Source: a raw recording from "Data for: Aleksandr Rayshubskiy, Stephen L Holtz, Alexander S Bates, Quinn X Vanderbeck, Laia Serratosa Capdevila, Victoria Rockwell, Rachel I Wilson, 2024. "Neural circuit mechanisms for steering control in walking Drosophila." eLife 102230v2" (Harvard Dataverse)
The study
The authors examine neural circuits that control steering in walking flies. This deposit holds 177 two-photon trials of the central complex from four experimental and four control flies, apparently made to test the effect of activating P-EN1 neurons; controls apparently lack the P-EN1 driver.

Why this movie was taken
It is one 60.5 s trial (experimental fly 19, trial 14), not chosen for its content. Inferred from file labels: GCaMP6f (brighter when calcium rises) in E-PG compass neurons, and the ATP-gated channel P2X2 in P-EN1 neurons; fly alive, tethered on a ball. Top: green is channel 1 (inferred GCaMP6f), magenta the red detector (source unknown). Bottom: green dF/F of the same field, black-red-yellow-white for 0 to 2.9, baseline each pixel's 20th percentile. Inferred pump puffs (presumably ATP; dose and site unrecorded) at 4.0, 11.1, 21.5, 30.1, 42.6 and 51.4 s. 250 frames, 0.242 s each; each averages 3 volumes of 16 planes, so depths overlap. Smoothed, no motion correction, so brain movement can change dF/F. Neuropil unnamed (possibly the ellipsoid body, obliquely); orientation and scale unknown. Walking not shown.

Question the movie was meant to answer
Does the level or position of the green calcium signal change over the trial, and do any changes bear a relation to the puff times?

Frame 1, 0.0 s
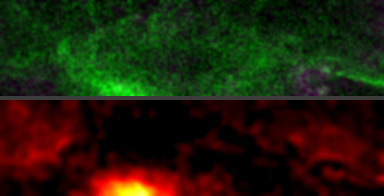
E-PG neurons are the fly's compass cells. In other work, each fills one wedge of the ellipsoid body, a ring-shaped neuropil, and together they hold a single bump of activity whose position tracks heading. Local excitation and broad inhibition keep that bump compact. P-EN1 neurons receive E-PG input in the protocerebral bridge and project back to the ring with an angular offset, so when the fly turns, the more active side pushes the bump round [PMC5440168]. Here P-EN1 cells presumably carry P2X2, a cation channel that ATP opens. Puffs, the first due at 4.0 s, should depolarize those within reach, testing whether the compass can be displaced without a matching turn.

Before any puff, the E-PG population already has one dominant patch of high calcium. GCaMP6f brightens along a short lower-left stretch of a faint curved neuropil, where dF/F exceeds roughly 2, while the rest of the arbor sits near baseline. A weak glow to either side lies outside the arbor, so it is not a second site of compass activity. The patch is what a heading bump would look like, although it is cut off by the field edge, so its full width is hidden. Because baseline is each pixel's 20th percentile, these arbors must be much quieter at other times in the trial, so activity here is not fixed.

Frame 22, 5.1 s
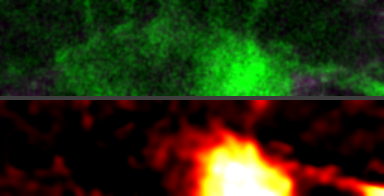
The E-PG activity behaves like a single mobile bump, and it travels even before the first puff. High GCaMP6f calcium crosses from the lower left to the lower right by 0.2 s and sits on the right flank by 1.0 to 1.2 s. It then fades along the cut-off lower edge, reappears on the left flank at 2.4 s and climbs onto the upper arc by 3.4 s. The arbor's outline holds almost still until 2.4 s, so activity is passing between wedges, probably as the fly turns; a brief slide of the brain toward the cut-off edge near 2.9 s does not account for it.

After the 4.0 s puff the bump appears to retrace its path. By 4.4 s calcium has left the upper arc for the lower left, at 4.6 s it spans the whole lower edge with two peaks, and by 4.9 to 5.1 s one patch fills the right flank, broader and far stronger than on its earlier visit, with dF/F reaching the top of the scale. The brain slides toward the edge again as this happens, but the right flank still brightens when followed in the tissue. P2X2-driven P-EN1 output could add excitation there and push the bump round, but a reversed turn could move it similarly. One puff, amid such spontaneous movement, cannot separate these.

A neurite bundle beside the right flank brightened with the upper-arc bump at 3.6 s; its apparent rise at 5.1 s is displacement.

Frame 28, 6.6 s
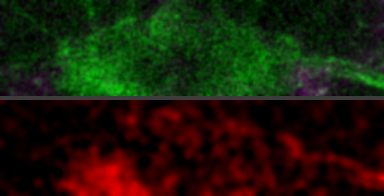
The E-PG population drops its strong right-flank activity and re-forms a weaker patch on the left flank, so the large response after the puff is brief. Right-flank dF/F falls from the top of the scale at 5.1 s to little above baseline by 5.8 s, about as fast as GCaMP6f is known to decay once firing stops. The last strong calcium there hugs the cut-off lower edge, where both flanks glow weakly at 5.8 s. The left patch then extends upward through 6.3 s. The bump probably passed through the hidden lower sector, but one patch fading as another grew would look similar.

As the bump weakens, the rest of the arc rises from near zero to a faint, diffuse signal, perhaps because broad inhibition relaxes. The brain is still displaced toward the cut-off edge until about 5.8 s and then settles back, so movement could contribute, and it explains why the side bundle looks bright for longer than the patch. With no new puff, the shift to the left reflects either an outlasting P-EN1 effect or a turn.

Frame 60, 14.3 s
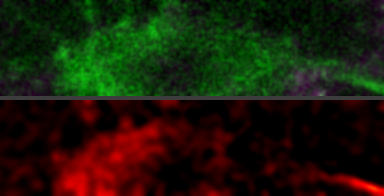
The E-PG bump regains full strength without a puff, settles on the left flank, and then crosses to the lower right just after the second puff. After calcium becomes weak and split between the upper arc and right flank at 7.8 s, one compact patch near the top of the scale dominates the upper arc at 9.0 to 9.2 s, five seconds after the last puff. High dF/F therefore does not by itself indicate P-EN1 drive; recurrent excitation or faster turning could produce it.

Activity moves to the left flank by 9.7 s and lingers there for over a second. At 11.4 s, 0.3 s after the 11.1 s puff, it begins to spread along the cut-off lower edge, at 11.7 s it has two peaks, and by 11.9 s a single patch at the top of the scale holds the lower right. The crossing continues the earlier direction of travel, but it follows a pause and coincides with the puff, so P-EN1 drive is plausible. The displacement is unstable: calcium is back on the lower left at 12.9 s, on the lower right at 13.1 s, and strong on the left flank at 13.6 to 13.8 s, before fading by 14.3 s.

The side bundle brightens strongly at 9.2 s, as it did with the upper-arc bump at 3.6 s, so it may carry neurites of E-PG cells serving that arc.

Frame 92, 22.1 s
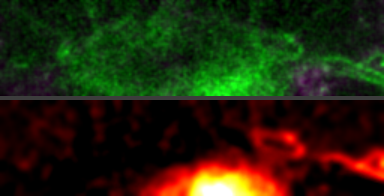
The E-PG compass goes from a nearly flat state to one intense bump just after the third puff, the clearest puff-timed change so far. The left-flank patch strengthens at 15.0 to 15.6 s, then fades by 17.0 s. Until 20.9 s the ring holds only weak, diffuse calcium, mostly on the left and upper arc, perhaps because the fly is walking little; bump amplitude falls in resting flies in other work.

At 21.6 s, as the 21.5 s puff arrives, a modest patch is still on the lower left and the lower right is at baseline. By 21.9 s calcium runs along the lower edge to a strong peak on the lower right, and by 22.1 s dF/F reaches the top of the scale there, while the opposite arc drops to near zero, as expected if recurrent inhibition silences competing wedges. The onset thus follows the puff by about 0.4 s. Strong activity appeared in this general region after both earlier puffs, so P-EN1 drive onto a preferred sector becomes more plausible, though a turn could still explain it.

The side bundle now shows a fork and a thin loop appears at the right tip. The brain has barely shifted sideways, so these may be neurites of lower-right cells rising with the bump, although a change of focus could also reveal them.

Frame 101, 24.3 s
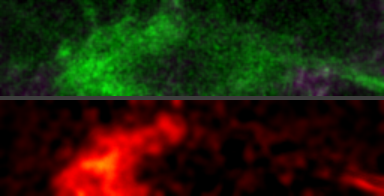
The E-PG bump leaves its post-puff position and travels along the lower ring to the left flank. Strong calcium holds on the lower right through 22.4 to 22.6 s, then by 22.8 s drops to a weaker band joining both sides along the cut-off edge. It gathers on the lower left by 23.3 s, dims at 23.8 s, and at 24.3 s extends up the left flank to the upper arc. The band strengthens the earlier guess that the bump can pass through the hidden lower sector, although fading and growing patches could still overlap.

Strong lower-right activity followed by left-flank activity now occurs after all three puffs. P-EN1 drive could displace the bump briefly before it returns toward the left-flank position last seen clearly at 15.6 s. In other work, flies make compensatory turns after abrupt heading errors [PMC10881397]; without walking data, this remains a guess.

The brain slides toward the cut-off edge at 22.6 s and recovers within a second, hiding part of the band. The loop and fork fade as lower-right calcium falls, which fits neurites of those cells.

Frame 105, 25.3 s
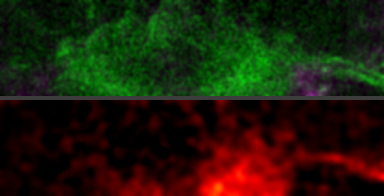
The E-PG bump reverses and swings back to the lower right with no puff: the last was 3.8 s earlier and the next is not due until 30.1 s. Calcium first leaves the upper arc and concentrates low on the left flank at 24.5 s. By 24.8 s it has weakened there while a faint patch appears opposite. The two are similarly weak at 25.0 s, and by 25.3 s the right patch dominates, strongest at the cut-off edge, while the left is near baseline.

The upper arc between them stays dim, so the bump probably crossed the hidden lower sector, as a quick turn would produce. GCaMP6f's slow decay could explain the brief overlap, but a jump between sectors remains possible.

This weakens my case for a P-EN1-preferred sector and for a lasting return to the left after the third puff, since the bump reaches the lower right unaided. The visit is much weaker than the puff-timed ones, though, with dF/F peaking near 1.5 rather than at the top of the scale. The brain is steady here, and the bundle's two strands separate as the right patch rises, without the clear side branch seen at 22.1 s.

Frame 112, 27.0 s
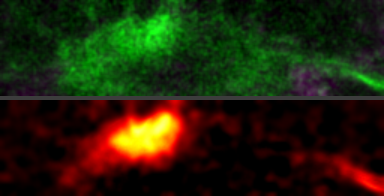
The E-PG bump turns back again and moves from the lower right, up the left flank, to the upper arc in under two seconds, with no puff to drive it. The right patch weakens by 25.5 s, when both sides are dim. Calcium then builds on the lower left by 25.8 s and concentrates on the left flank at 26.2 to 26.5 s. This again fits passage through the hidden lower sector, though the crossing itself is unseen.

The last step is the most abrupt: at 26.7 s activity is weak and spread from the left flank onto the upper arc, and one frame later a compact patch near the top of the scale dominates the arc. The bump probably spread thin as it moved between wedges, then recurrent excitation rebuilt it while inhibition quieted the rest. Raw GCaMP6f brightens too, so a low baseline alone does not explain this. As at 9.2 s, the strongest E-PG activity needs no recent puff. The side bundle's lower strand brightens in the same frame, as it did with the upper-arc bumps at 3.6 and 9.2 s, so it probably carries neurites of cells serving that arc.

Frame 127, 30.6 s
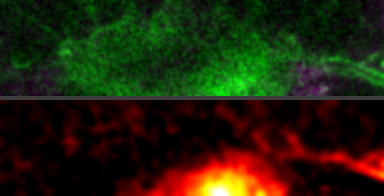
The E-PG compass makes its best puff-timed shift so far, from a bump that had only been wandering within the left half of the ring. The upper-arc bump first intensifies to the top of the scale by 27.7 s, then by 28.2 s spreads down the left flank. It returns to the upper arc at 28.9 s, reaches low on the left flank at 29.6 s, and is climbing back toward the upper arc at 30.1 s, when the fourth puff is due. At 30.4 s the old patch is weak and a faint one has appeared opposite; by 30.6 s those left wedges are near baseline and a strong bump occupies the lower right, against the cut-off edge.

Unlike after the second puff, no movement toward this site was under way; the bump was heading away from it. P-EN1 cells opened by ATP probably excite lower-right wedges, and recurrent inhibition then silences the old bump. This revives the preferred-sector idea, although the unaided visit at 25.3 s means a quick turn remains possible.

The side bundle's fork and tip loop return with the lower-right bump, as at 22.1 s. The brain barely shifts in plane, so calcium in those cells' neurites is a better explanation than movement, though a focus change is not excluded.

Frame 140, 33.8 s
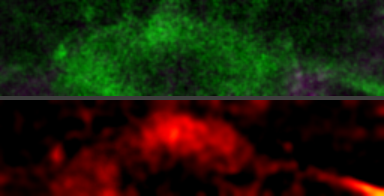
The E-PG bump outlasts the fourth puff, holding the right side for nearly three seconds with one brief interruption, and then moves on round the ring. Calcium on the lower right grows at 31.1 s and shifts onto the right flank by 31.6 s with dF/F at the top of the scale, leaving the left flank near baseline. GCaMP6f would decay sooner, so these cells must still be firing. At 32.1 s the right patch weakens as calcium appears on the lower left, and at 32.3 s that lower-left patch, above 2 in dF/F, briefly outranks it. This looks like the leftward return seen after earlier puffs, begun and then abandoned, though a small shift of the brain accompanies it.

The right flank wins again by 32.6 to 32.8 s, and activity then slides over the right shoulder by 33.3 s and weakens on the upper arc at 33.8 s, with faint activity on the left flank. Unlike after the third puff, the bump does not finally retrace the lower ring but goes on in the direction of its post-puff shift. A P-EN1 push that keeps rotating the bump, or a sustained turn, fits this better than a fixed preferred sector.

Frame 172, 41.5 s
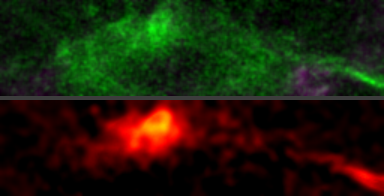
The E-PG bump nearly dies out, then swings one way and back again with no puff, ending strong on the upper arc. Calcium is faint along the whole upper arc by 35.0 s. A moderate patch appears on the right flank at 36.2 s, and at 36.4 s activity is split weakly between there and the upper arc. It shifts to the upper arc and then the left flank by 37.2 s, reaches the lower right by 37.7 s with a small patch remaining on the lower left, and peaks on the right flank at 38.1 s.

The direction then reverses. Calcium dims on the lower right by 38.4 s, appears on the lower left edge at 38.9 s, climbs the left flank by 39.4 s, and is spread between left flank and upper arc at 40.3 s, before a compact, strong bump settles on the upper arc by 41.3 to 41.5 s. Over this last half circuit the bump moves as a sustained turn would drive it, while the earlier steps could be jumps made when it was weak. The continued rotation I linked to the fourth puff therefore did not last, which limits any P-EN1 effect to a few seconds.

The side bundle is dim while the ring is faint; its apparent activity near 35.5 to 36.0 s is brain movement. It brightens again with the upper-arc bump.

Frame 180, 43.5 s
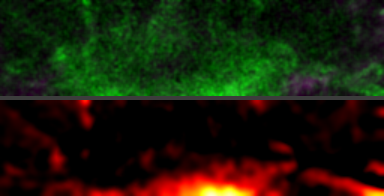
The fifth puff catches the E-PG bump already moving, then comes a jump much like the one after the fourth. Calcium is still strong on the upper arc at 41.8 s, weakens and stretches toward the left flank by 42.5 s, and sits there at moderate strength at 42.8 s, just after the 42.6 s puff. At 43.0 s that patch has dimmed and a similarly weak one has appeared on the lower right; by 43.2 s the left wedges are near baseline and the lower right is strong, becoming stronger and broader by 43.5 s.

The puff did not start the rotation, but the abrupt step and gain in strength fit P-EN1 excitation with recurrent inhibition silencing the old bump. Strong lower-right activity has now followed all five puffs. Because the bump was also on the left flank just before the fourth, a fixed target and a fixed rotation remain hard to tell apart.

The loop at the right tip returns. From 43.2 s the brain slides toward the cut-off edge, carrying lower tissue out of view, so this bump may be partly hidden rather than exaggerated. The shift does not erase the left patch, which also falls when followed in the tissue.

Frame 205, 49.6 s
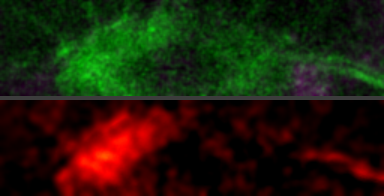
The E-PG bump goes back to the left flank within about three seconds of the fifth puff, so this displacement too is brief. By 44.5 s lower-right calcium has dropped to a weaker band with peaks on both sides of the cut-off edge, and by 45.4 s a strong patch holds the lower left flank while the right is near baseline. This repeats the course after the third puff, not the onward rotation after the fourth, so any P-EN1 push does not set the later direction. A compensatory turn or network relaxation could return the bump.

Without another puff, activity fades to a weak left-to-upper-arc signal at 46.7 s, reappears moderately on the lower right at 47.6 s, nearly vanishes at 48.6 s, then re-forms on the left flank by 49.6 s. These may be fast turns or jumps while the bump is weak. The brain is steady at 47.6 s, so lower-right activity does not require movement, but dF/F peaks near 1.5, well below the level after the puff. The bundle's two strands separate faintly then, again as the right side becomes active.

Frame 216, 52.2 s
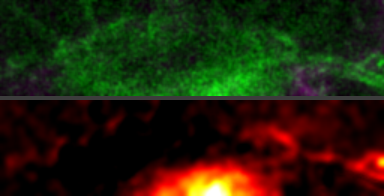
The sixth puff again turns a weak E-PG bump into an intense one on the lower right, completing the pattern across all six. The left-flank bump tightens low on the flank by 50.1 s, then dims and stays weak there until the 51.4 s puff. At 51.8 s only a faint band joins both sides along the cut-off edge; at 52.0 s a stronger patch lies near its middle, and by 52.2 s dF/F is off scale to the right of it and the left flank is near zero.

The bump seems to sink toward the edge before the puff, but the brain itself is sliding that way between 51.0 and 51.5 s, and little drift remains when the tissue is followed. The shift and the gain in strength therefore both come after the puff. A delay of 0.4 to 0.8 s, similar to the earlier puffs, suits ATP diffusing to P-EN1 cells, which then excite E-PG wedges while recurrent inhibition silences rivals.

The side bundle's apparent rise before the puff is the same displacement. Its fork and the tip loop return with the lower-right bump, once the brain has moved back, so they probably belong to cells active there.

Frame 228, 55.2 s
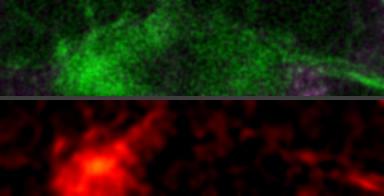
The E-PG bump keeps strengthening after the sixth puff, then collapses and re-forms on the left flank, so this displacement is also brief. Calcium spreads from the lower edge well up the right flank, peaking off scale at 52.7 s while the opposite wedges are near zero. Raw GCaMP6f brightens there too, so tissue shifting at the cut-off edge is unlikely to explain it all. The early direction resembles the onward push after the fourth puff.

By 53.7 s the right patch is weak and a separate faint patch appears on the upper arc, as if inhibition had relaxed and let a rival rise. That rival does not win: by 54.2 s the lower left dominates, and activity climbs the left flank by 55.2 s. A jump or a fast turn through the hidden sector could do this.

The return restores roughly the pre-puff position, about 2.8 s after the puff, as after the fifth. Fading P-EN1 drive followed by a compensatory turn is plausible, but needs walking data.

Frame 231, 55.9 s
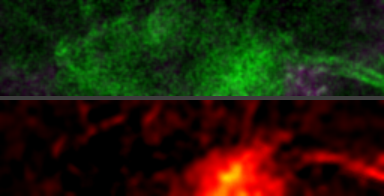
The E-PG bump moves from the left flank to the lower right in about half a second without a puff; the last was at 51.4 s. Left-flank calcium drops sharply by 55.4 s, when both sides are similarly weak. By 55.6 s the lower right is strong and the left near baseline, and by 55.9 s the new bump is slightly stronger still. The upper arc stays dim, so the bump either crossed the hidden lower sector in a fast turn or jumped as recurrent inhibition handed dominance to a rival. The brief overlap could be GCaMP6f decaying in wedges that had just stopped firing.

I gave too much weight to abruptness after the fourth to sixth puffs, because the network makes a similar switch unaided, though here dF/F peaks near 2, below the level after any puff. The stronger evidence is now the repeated timing across six puffs.

The bundle's strands separate again, with only a faint side branch, while the brain stays within a small fraction of the ring's size of where it was. This appearance therefore accompanies lower-right activity without ATP and without obvious movement.

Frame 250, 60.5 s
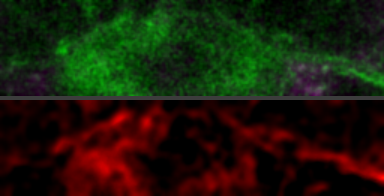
The E-PG bump collapses, flares again on the right, nearly dies out and re-forms on the upper arc and left flank, all without a puff. Lower-right calcium falls close to baseline at 56.1 to 56.4 s, then rebuilds at 56.6 s and reaches the top of the scale on the right flank at 56.9 s, more than five seconds after the last puff. By 57.3 s it is much weaker. At 58.3 s only a faint patch remains on the upper arc. This grows by 59.0 s with activity on the left flank, but at 60.0 s the lower right briefly leads again before a weak left-flank signal closes the trial at 60.5 s. The bump may have crossed the upper arc in a turn, or jumped when weakened inhibition let another site win.

An unaided lower-right visit thus ends much as the puff-timed ones did, and can match them in strength, so I was too ready to read those returns as fading P-EN1 drive and compensation.

Over the trial, E-PG activity changes in both level and position. Strong lower-right calcium follows every puff within a second, consistent with brief P-EN1 drive, but similar spontaneous visits mean one trial without walking data cannot establish cause.

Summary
E-PG compass neurons keep a single patch of activity on what is probably the ellipsoid body. In other work, local excitation and broad inhibition hold this bump together, and P-EN neurons move it as the fly turns [PMC5440168].

Here GCaMP6f calcium usually formed one dominant patch, low on the left at 0.0 s, whose position and strength changed repeatedly. It moved round the ring before any puff, was weak and diffuse from 17.0 to 20.9 s, and swung from the lower right through the left flank to the upper arc between 38.1 and 41.3 s. Lower-right or right-flank activity followed every puff (5.1, 11.9, 22.1, 30.6, 43.5 and 52.2 s), while opposite wedges fell near baseline. These episodes lasted about one to three seconds. The bump then returned left, except after the fourth puff, when it went on over the upper arc. Unaided lower-right visits came at 1.2, 25.3, 36.2, 38.1, 47.6, 55.9 and 56.9 s, all but the last weaker. The trial ended with weak activity, mainly on the left flank.

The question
Partly answered. Level and position clearly change: compare 0.0, 22.1, 49.6 and 60.5 s. A relation to the puffs is well supported in timing. Lower-right calcium was near baseline before each puff and strong within 0.4 to 0.9 s of all six; shifting the puff times along the trial matched this response in at most 2% of cases. The fourth puff (30.1 to 30.6 s) displaced a bump that was heading away. The same fly's other six-puff trial shows the same lower-right rise, and the one control trial with a clear bump shows none. Brain slides, several after puffs, do not explain it, since it survives in-plane alignment. This fits brief P-EN1 drive, but the unaided visit at 56.9 s was as strong. Without walking data and more controls, cause remains open.

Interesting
1. The side bundle's calcium follows where the bump is. Its lower strand brightens with the upper arc (9.2, 27.5, 41.3 s; correlation about 0.9) and its upper strand with the right flank (31.6, 52.7, 56.9 s; about 0.8). It probably carries E-PG neurites serving different wedges. The fork and tip loop, which appear with lower-right activity, may be more of these. Confidence is fairly high for the association, moderate for identity, because focus may also change; single-cell labelling would test it.

2. The bump often dims on both sides before another site wins (25.0, 30.4, 43.0, 55.4 s). It may jump when weak and slide when strong. Confidence is low, because the lower ring is hidden and GCaMP6f decays slowly. Faster whole-ring imaging with heading could separate jumps from turns.

3. Puffs found the bump on the upper arc, left flank or lower left, yet each sent it to the lower right. ATP may reach a limited set of P-EN1 cells and so impose one target rather than a fixed rotation. Confidence is low, because no puff came with the bump clearly on the right; moving the pipette and puffing at more starting positions would test it.

